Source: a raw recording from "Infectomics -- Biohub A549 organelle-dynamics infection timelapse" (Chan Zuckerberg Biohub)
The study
The archive collects 3D timelapses of live A549 human lung adenocarcinoma cells carrying fluorescent reporters, with or without flavivirus infection, on a combined label-free and light-sheet microscope. With this marker, 30 fields in five wells received Zika virus and 6 fields in one well were uninfected controls.

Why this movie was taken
It is one field of the Zika set (MOI 5), not chosen for what it shows. Left panel, fluorescence: green is G3BP1, a cytosolic protein that gathers in stress granules; magenta is pAL17, a viral infection reporter. The record does not give its design; from general knowledge, such flavivirus sensors are anchored in the endoplasmic reticulum and move into the nucleus when the viral protease cuts them. Right panel: label-free phase of the same field, one plane. 55 frames, 30 min apart, from 3 h to 30 h after infection (taking the archive's time as the first frame); 0.227 µm per pixel. The fluorescence is a projection that may not span the whole cell depth, with gamma 0.7 and fixed contrast; the brightest parts can saturate. Bleaching, drift and focus are uncorrected. Virus was added before filming began.

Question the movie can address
Do the distributions of G3BP1 and the reporter, and the shape and number of cells, change over time after Zika virus is added, and do cells differ?

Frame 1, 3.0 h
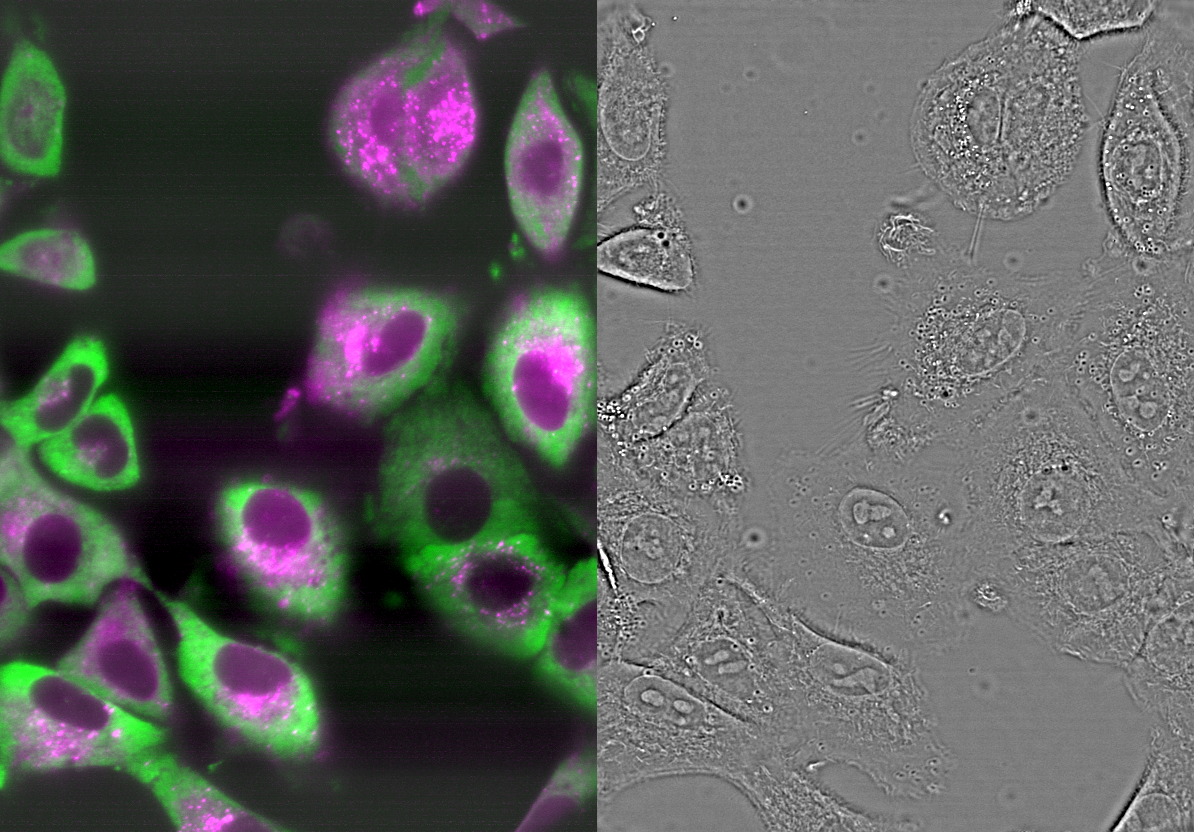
These A549 lung epithelial cells are early in Zika infection, and their cytoplasm shows no obvious stress response. Zika's RNA genome is translated at the endoplasmic reticulum (ER), where the viral protease helps cut the polyprotein and the membranes are remodelled into replication sites. Host cells can answer by halting translation, which lets G3BP1 condense with stalled mRNA into stress granules; other work shows that flaviviruses often suppress this. The film can test whether either response appears, and in which cells.

G3BP1 is spread through the cytoplasm and largely excluded from nuclei, without clear granules, as expected while translation continues. pAL17 is concentrated beside the nucleus in many cells, consistent with ER-rich cytoplasm, though its bright puncta may be vesicles or reporter aggregates. Many nuclei already carry a moderate, even pAL17 signal, about 0.7 times that of the surrounding cytoplasm. Uninfected fields of the same experiment show the same ratio, so this is baseline leakage or overlap in the projection; a rise within a given cell would be better evidence of cleavage.

The cells differ at the outset: two closely apposed cells, possibly recent sisters, are full of pAL17 puncta with little G3BP1, while a spread neighbour has almost no pAL17. Most are attached and flattened, with intact nuclei and distinct nucleoli.

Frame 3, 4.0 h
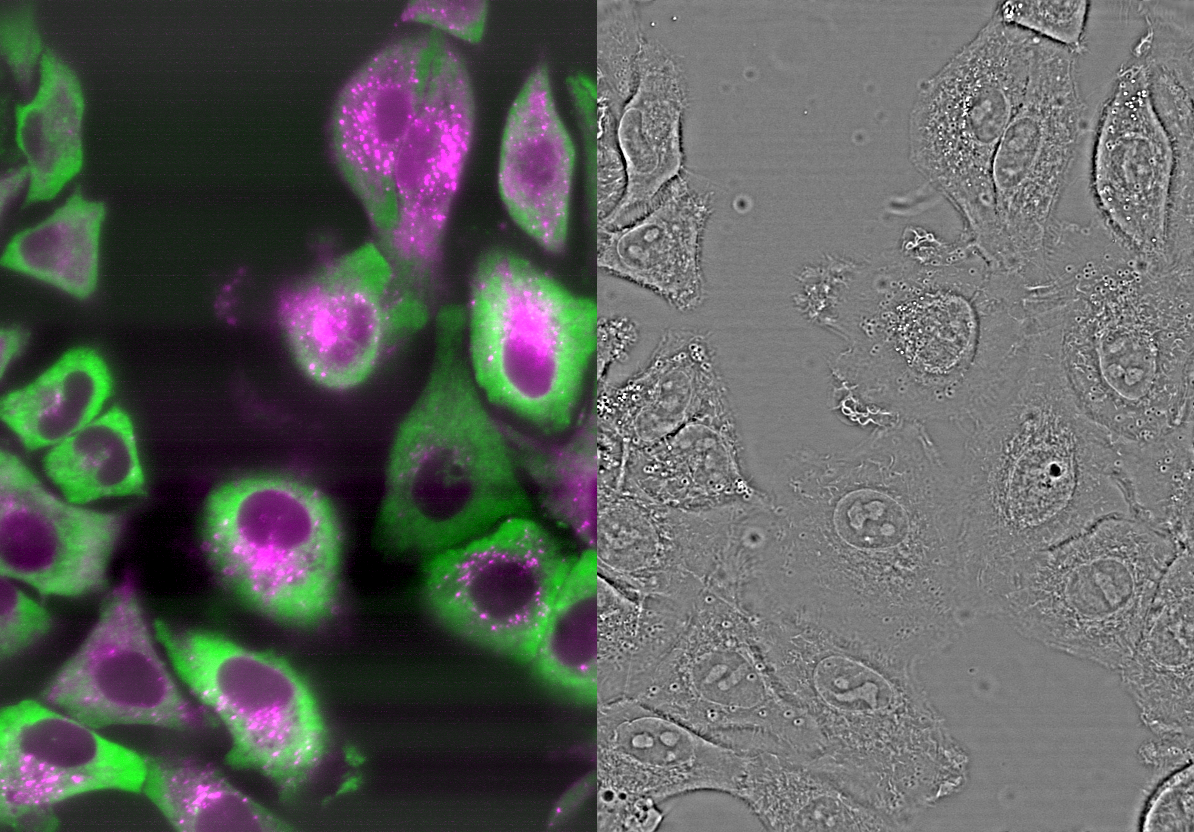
Over this hour the cells mostly move and ruffle, and neither infection readout has clearly changed. G3BP1 stays diffuse, with no stress granules, and nuclear pAL17 shows no sustained rise in any cell I can follow, as expected if viral protease is still scarce.

Thin, curved folds rise at several free margins and change shape or place within 30 min, so these are probably actin-driven membrane ruffles. The central cell pulls in and rounds, bringing its perinuclear pAL17 partly over the nucleus, so that overlap is not evidence of cleavage. Its G3BP1-dim neighbour narrows into a tapered process and carries a dense round body at its nucleus, where G3BP1 outlines small dark spaces. These are probably vacuoles, perhaps from macropinocytosis, rather than condensates.

The pAL17-rich pair elongates toward the central cell. Its two nuclei lie close together across a visible cell boundary, which would fit sisters from a recent division, although that division was not filmed.

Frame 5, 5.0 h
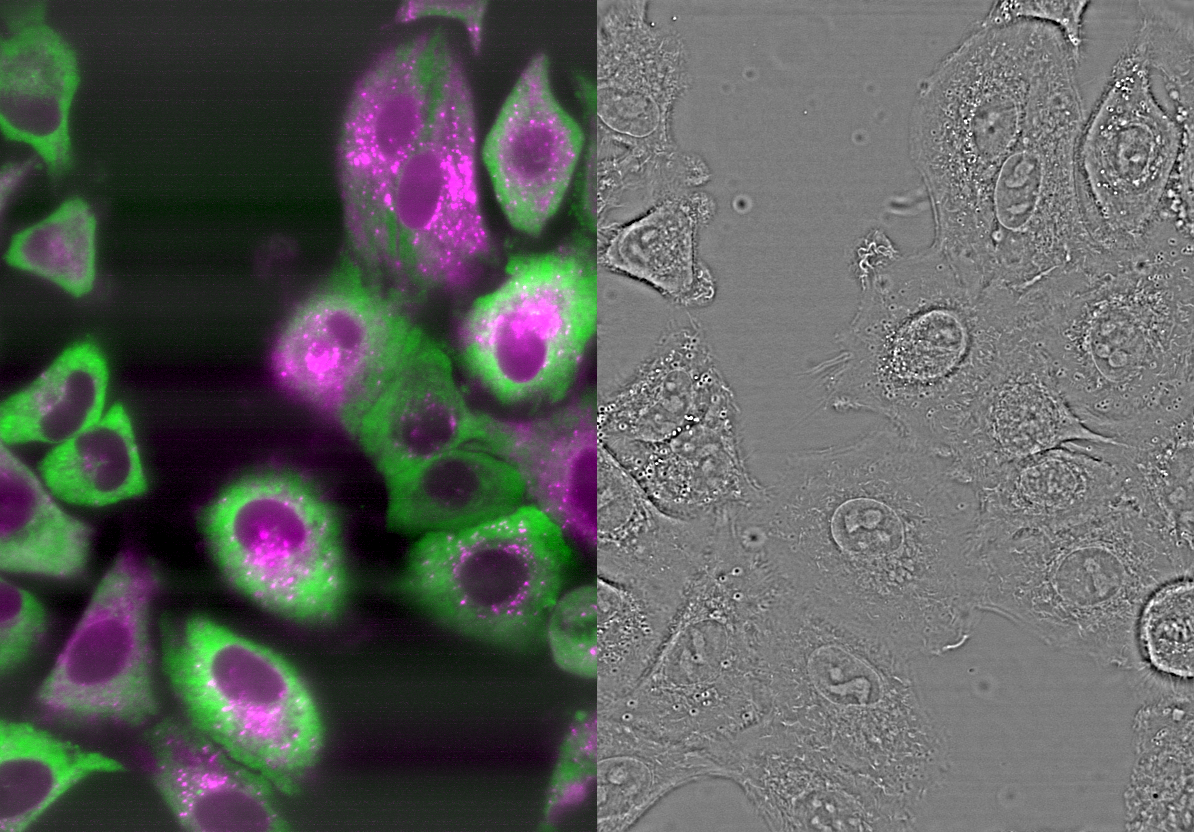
The low-pAL17 cell divides within this hour, showing that at least this cell still completes mitosis after virus exposure. At 4.5 h it has pulled in, leaving fine fibres attached around it, and G3BP1 fills the former nuclear area except for a faint central band. That fits nuclear envelope breakdown, with chromosomes probably aligned at metaphase. By 5.0 h two adjoining daughters have flattened and again exclude G3BP1 from separate nuclei. The tapering I described at 4.0 h was therefore probably the start of mitotic retraction.

The pAL17 puncta lay mainly to one side of the band, and one daughter now holds most of them. Division can thus create differences in reporter level unrelated to infection. A cell at the right margin has also rounded, with G3BP1 throughout and internal dark bars, so it is probably in mitosis too.

Elsewhere G3BP1 remains diffuse, and I see no clear nuclear gain of pAL17 that would suggest cleavage.

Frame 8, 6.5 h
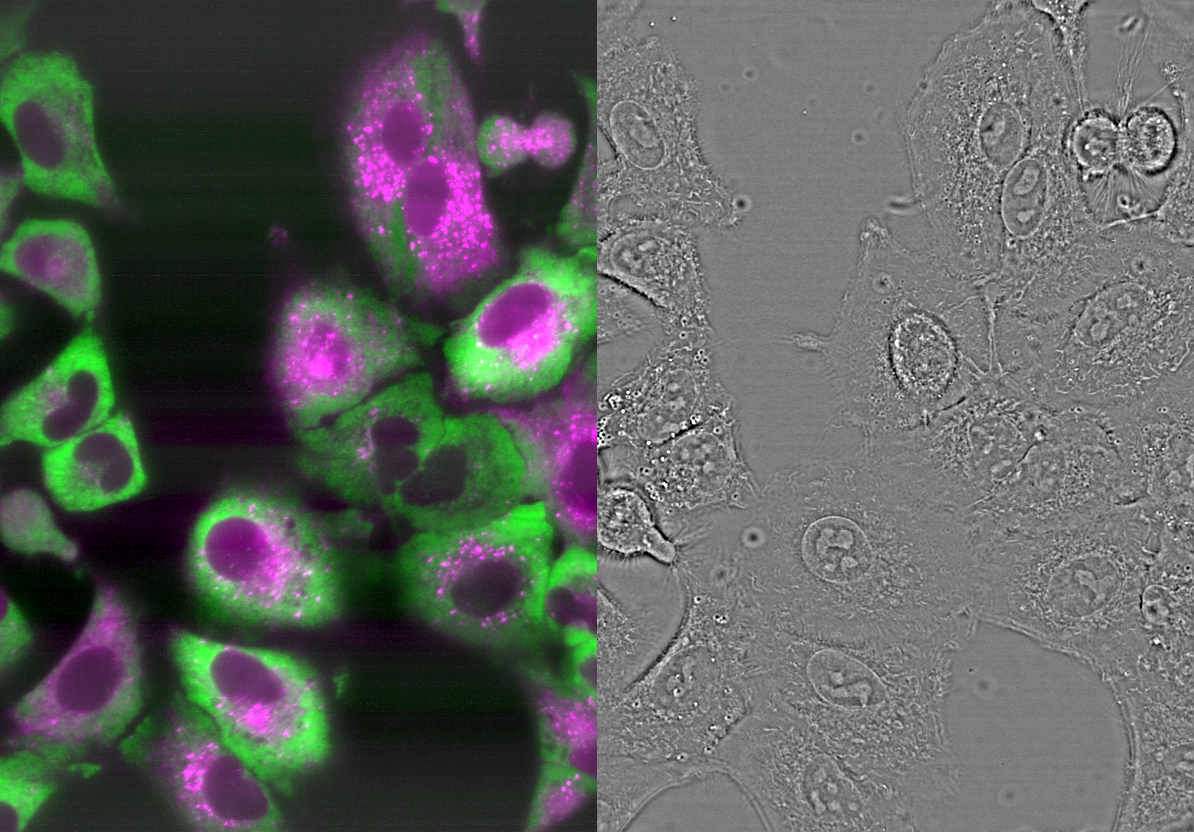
Cell division dominates this interval: Zika-exposed cells are still passing through mitosis, with no visible stress-granule response. The spindle-shaped cell beside the pAL17-rich pair stays attached through 6.0 h, then by 6.5 h has become two rounded lobes joined by a narrow waist and held by retraction fibres. It has therefore reached cytokinesis within about 30 min, and pAL17 enters both lobes. The rounded right-margin cell has given way to two flatter cells with separate nuclei, supporting my earlier reading of mitosis. A left-margin cell retracts and rounds by 6.5 h, perhaps entering mitosis, though detachment is possible.

The first daughters keep spreading while their nuclei enlarge, as expected when chromatin decondenses and nuclear import resumes. One nucleus becomes indented or lobed, with pAL17 puncta alongside.

In the G3BP1-bright cell next to the central cell, pAL17 overlies the nucleus at 5.5–6.0 h, then lies beside it again at 6.5 h. This reversal fits shifting perinuclear membranes, not reporter cleavage.

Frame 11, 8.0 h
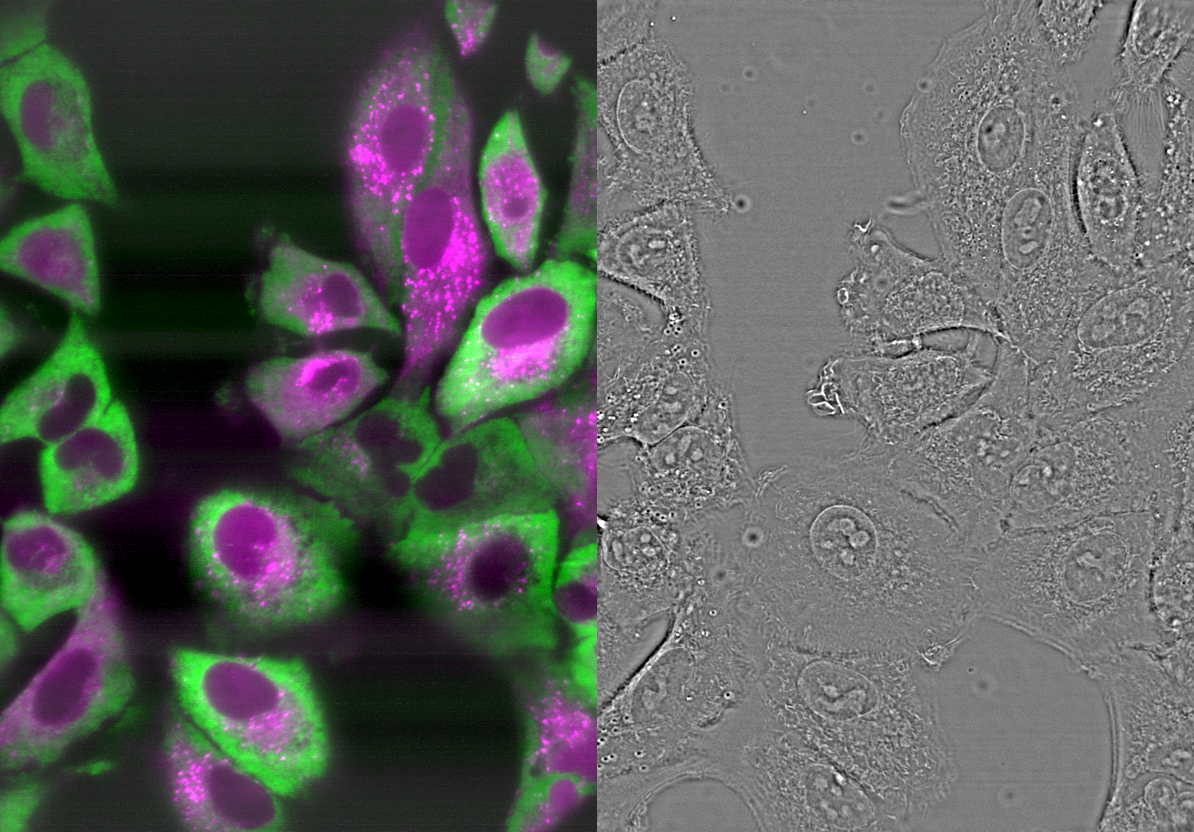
The central cell divides, so mitosis continues in virus-exposed cells while neither infection readout clearly changes. By 7.5 h it has rounded up on radiating retraction fibres, and G3BP1 enters most of the former nuclear area around an irregular dark region, probably condensed chromosomes. By 8.0 h two daughters with separate nuclei are spreading apart, with ruffled outer margins. The rounding noted at 4.0 h was therefore either a transient contraction or a very early, slow retraction. One daughter has pAL17 concentrated across its nucleus, the other a smaller cluster beside it. This asymmetry so soon after division more likely reflects unequal membrane inheritance than protease cleavage.

The spindle-shaped cell's daughters separate and elongate; one leaves most of its body outside the field. The left-margin cell respreads by 7.0 h with a visible nucleus, arguing against detachment and fitting mitotic exit, with any sister out of view. The lower cell of the pAL17-rich pair extends a tail into space opened by the central cell's retraction. G3BP1 still forms no convincing stress granules.

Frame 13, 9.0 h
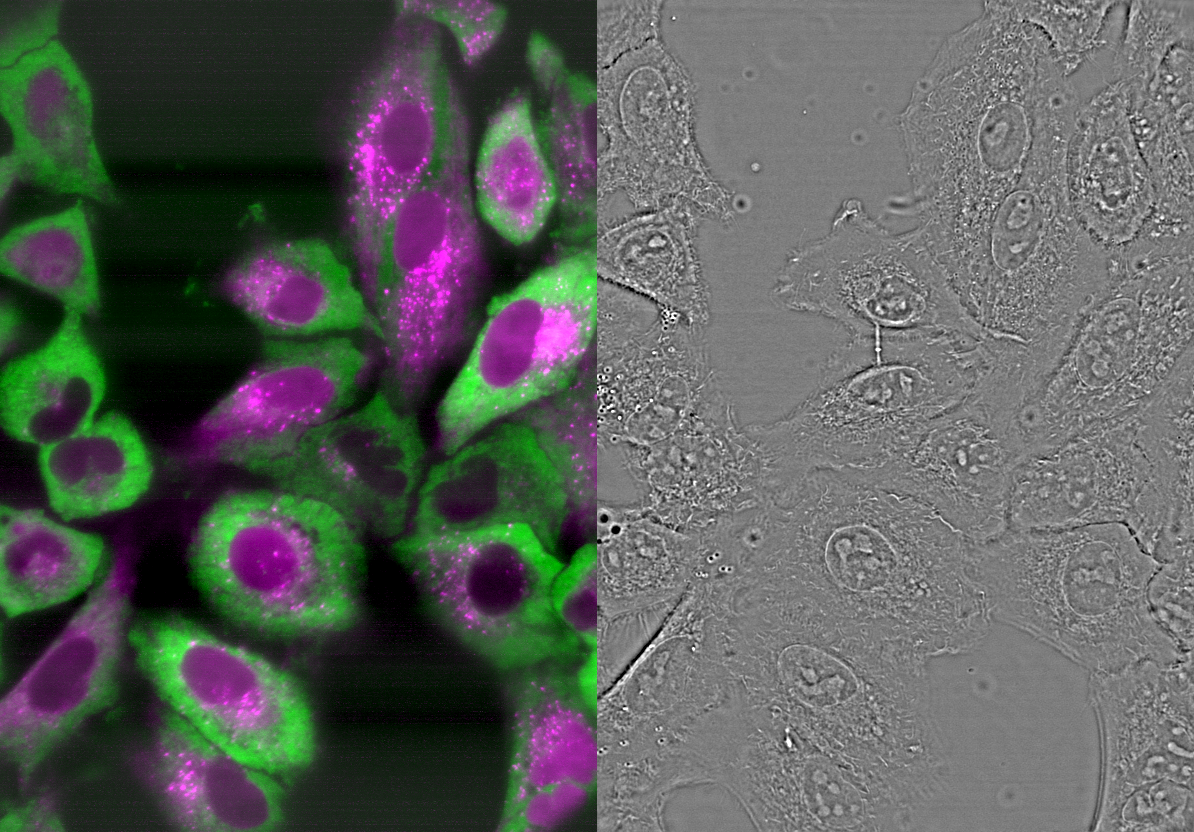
The central cell's daughters are re-entering interphase but probably have not finished abscission. A thin, straight strand seen in phase still links them near their nuclei at 8.5 and 9.0 h; it is most likely the intercellular bridge left by cytokinesis, though a retraction fibre is possible. Both daughters spread toward the open space, and their nuclei now show distinct nucleoli, as expected when chromatin decondenses and transcription resumes.

Their pAL17 settles into clusters on the side of each nucleus facing the gap, so the signal across one nucleus at 8.0 h was largely transient overlap or post-mitotic membrane arrangement. A moderate, even nuclear signal now fills both nuclei. That could be soluble reporter re-imported after mitosis, and it does not exceed the level in many undivided neighbours, so it is weak evidence of cleavage.

One daughter of the first division keeps a deeply lobed nucleus about 4 h after mitosis, so the indentation is more than a brief exit stage. G3BP1 remains diffuse, without stress granules.

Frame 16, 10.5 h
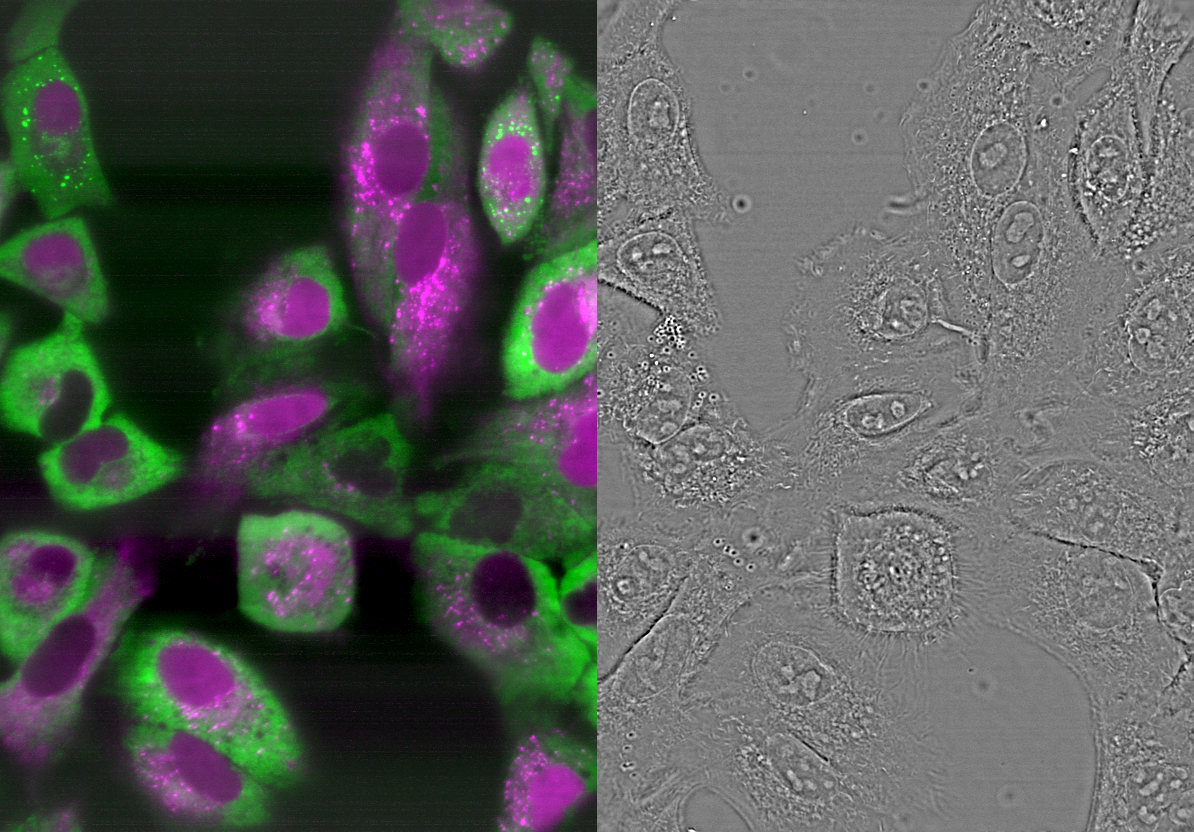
The first convincing G3BP1 condensation appears in two separate cells. G3BP1 is still essentially diffuse at 10.0 h, but by 10.5 h it has gathered into about twenty-five small, bright cytoplasmic foci in each of the upper-left cell and the small oval cell beside the pAL17-rich pair. Such rapid assembly from existing G3BP1 fits stress granules, for which viral double-stranded RNA acting through PKR and eIF2α is a plausible trigger. However, in A549 cells double-stranded RNA mainly induces small, round RNase L-dependent bodies that also contain G3BP1 and form without PKR [PMC7008361; PMC10830107], and this movie cannot tell the two apart or exclude other stress. Most neighbours stay diffuse, so the response differs between cells.

The oval cell's nuclear pAL17 looks more evenly filled than at 9.0 h. In the upper cell of the bottom-left pair, which has not divided, the nucleus is now about 1.5 times as bright as its cytoplasm, an early sign of probable cleavage.

The broad cell below the central daughters enters mitosis between 10.0 and 10.5 h: it retracts on radiating fibres, and G3BP1 mixes into its former nuclear area. Its strong nuclear pAL17 disperses, suggesting much of that signal was a soluble nuclear pool rather than overlap.

The presumed bridge between the central daughters is gone by 9.5 h, consistent with abscission or displacement.

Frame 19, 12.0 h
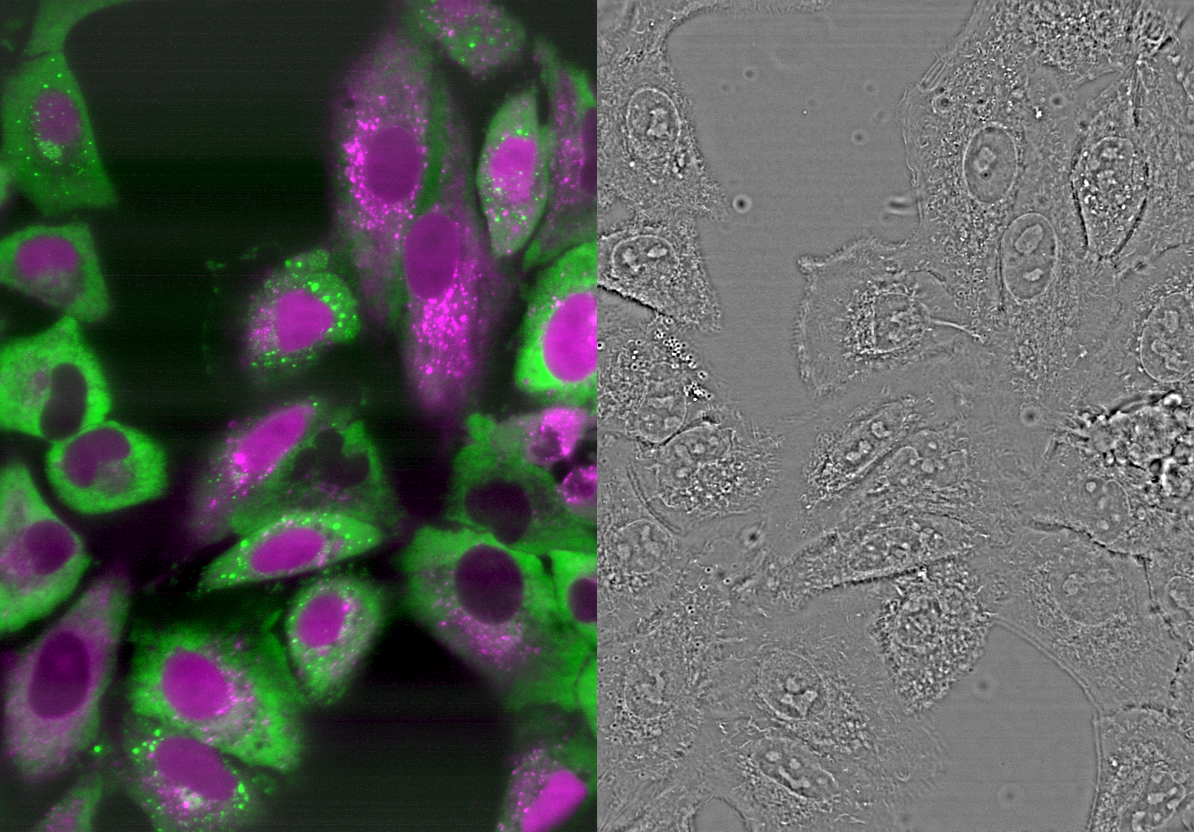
Two infection-linked responses now spread together but selectively: nuclear pAL17 rises in cells that have not divided, and more cells condense G3BP1. In the upper cell of the bottom-left pair the nucleus becomes about twice as bright as its cytoplasm by 12.0 h, and its lower partner and the G3BP1-bright cell at the right margin also gain. Mitotic mixing cannot explain this, so viral cleavage of the reporter is the likeliest cause.

By 11.0 h the mitotic cell is in cytokinesis, and at 11.5 h its two daughters have separate nuclei and diffuse G3BP1; by 12.0 h both contain foci. The upper central daughter also condenses G3BP1 between 11.5 and 12.0 h, as does the lower cell of the bottom-left pair, while the cell at the top edge does so by 11.5 h. The upper-left cell keeps its foci and adds a bright juxtanuclear cluster by 11.5 h, so once formed the response can last at least 1.5 h. Translation arrest through PKR or mRNA decay through RNase L could each produce it.

Most responders have strong nuclear pAL17, whereas several dark-nucleus cells stay diffuse. That fits an infection link, but some bright-nucleus cells lack foci. The new daughters' nuclear refilling probably reflects post-mitotic import.

A right-margin cell loses even nuclear pAL17 as it contracts at 11.5 h, then becomes irregular and apparently blebbed: blebbing mitosis or early death.

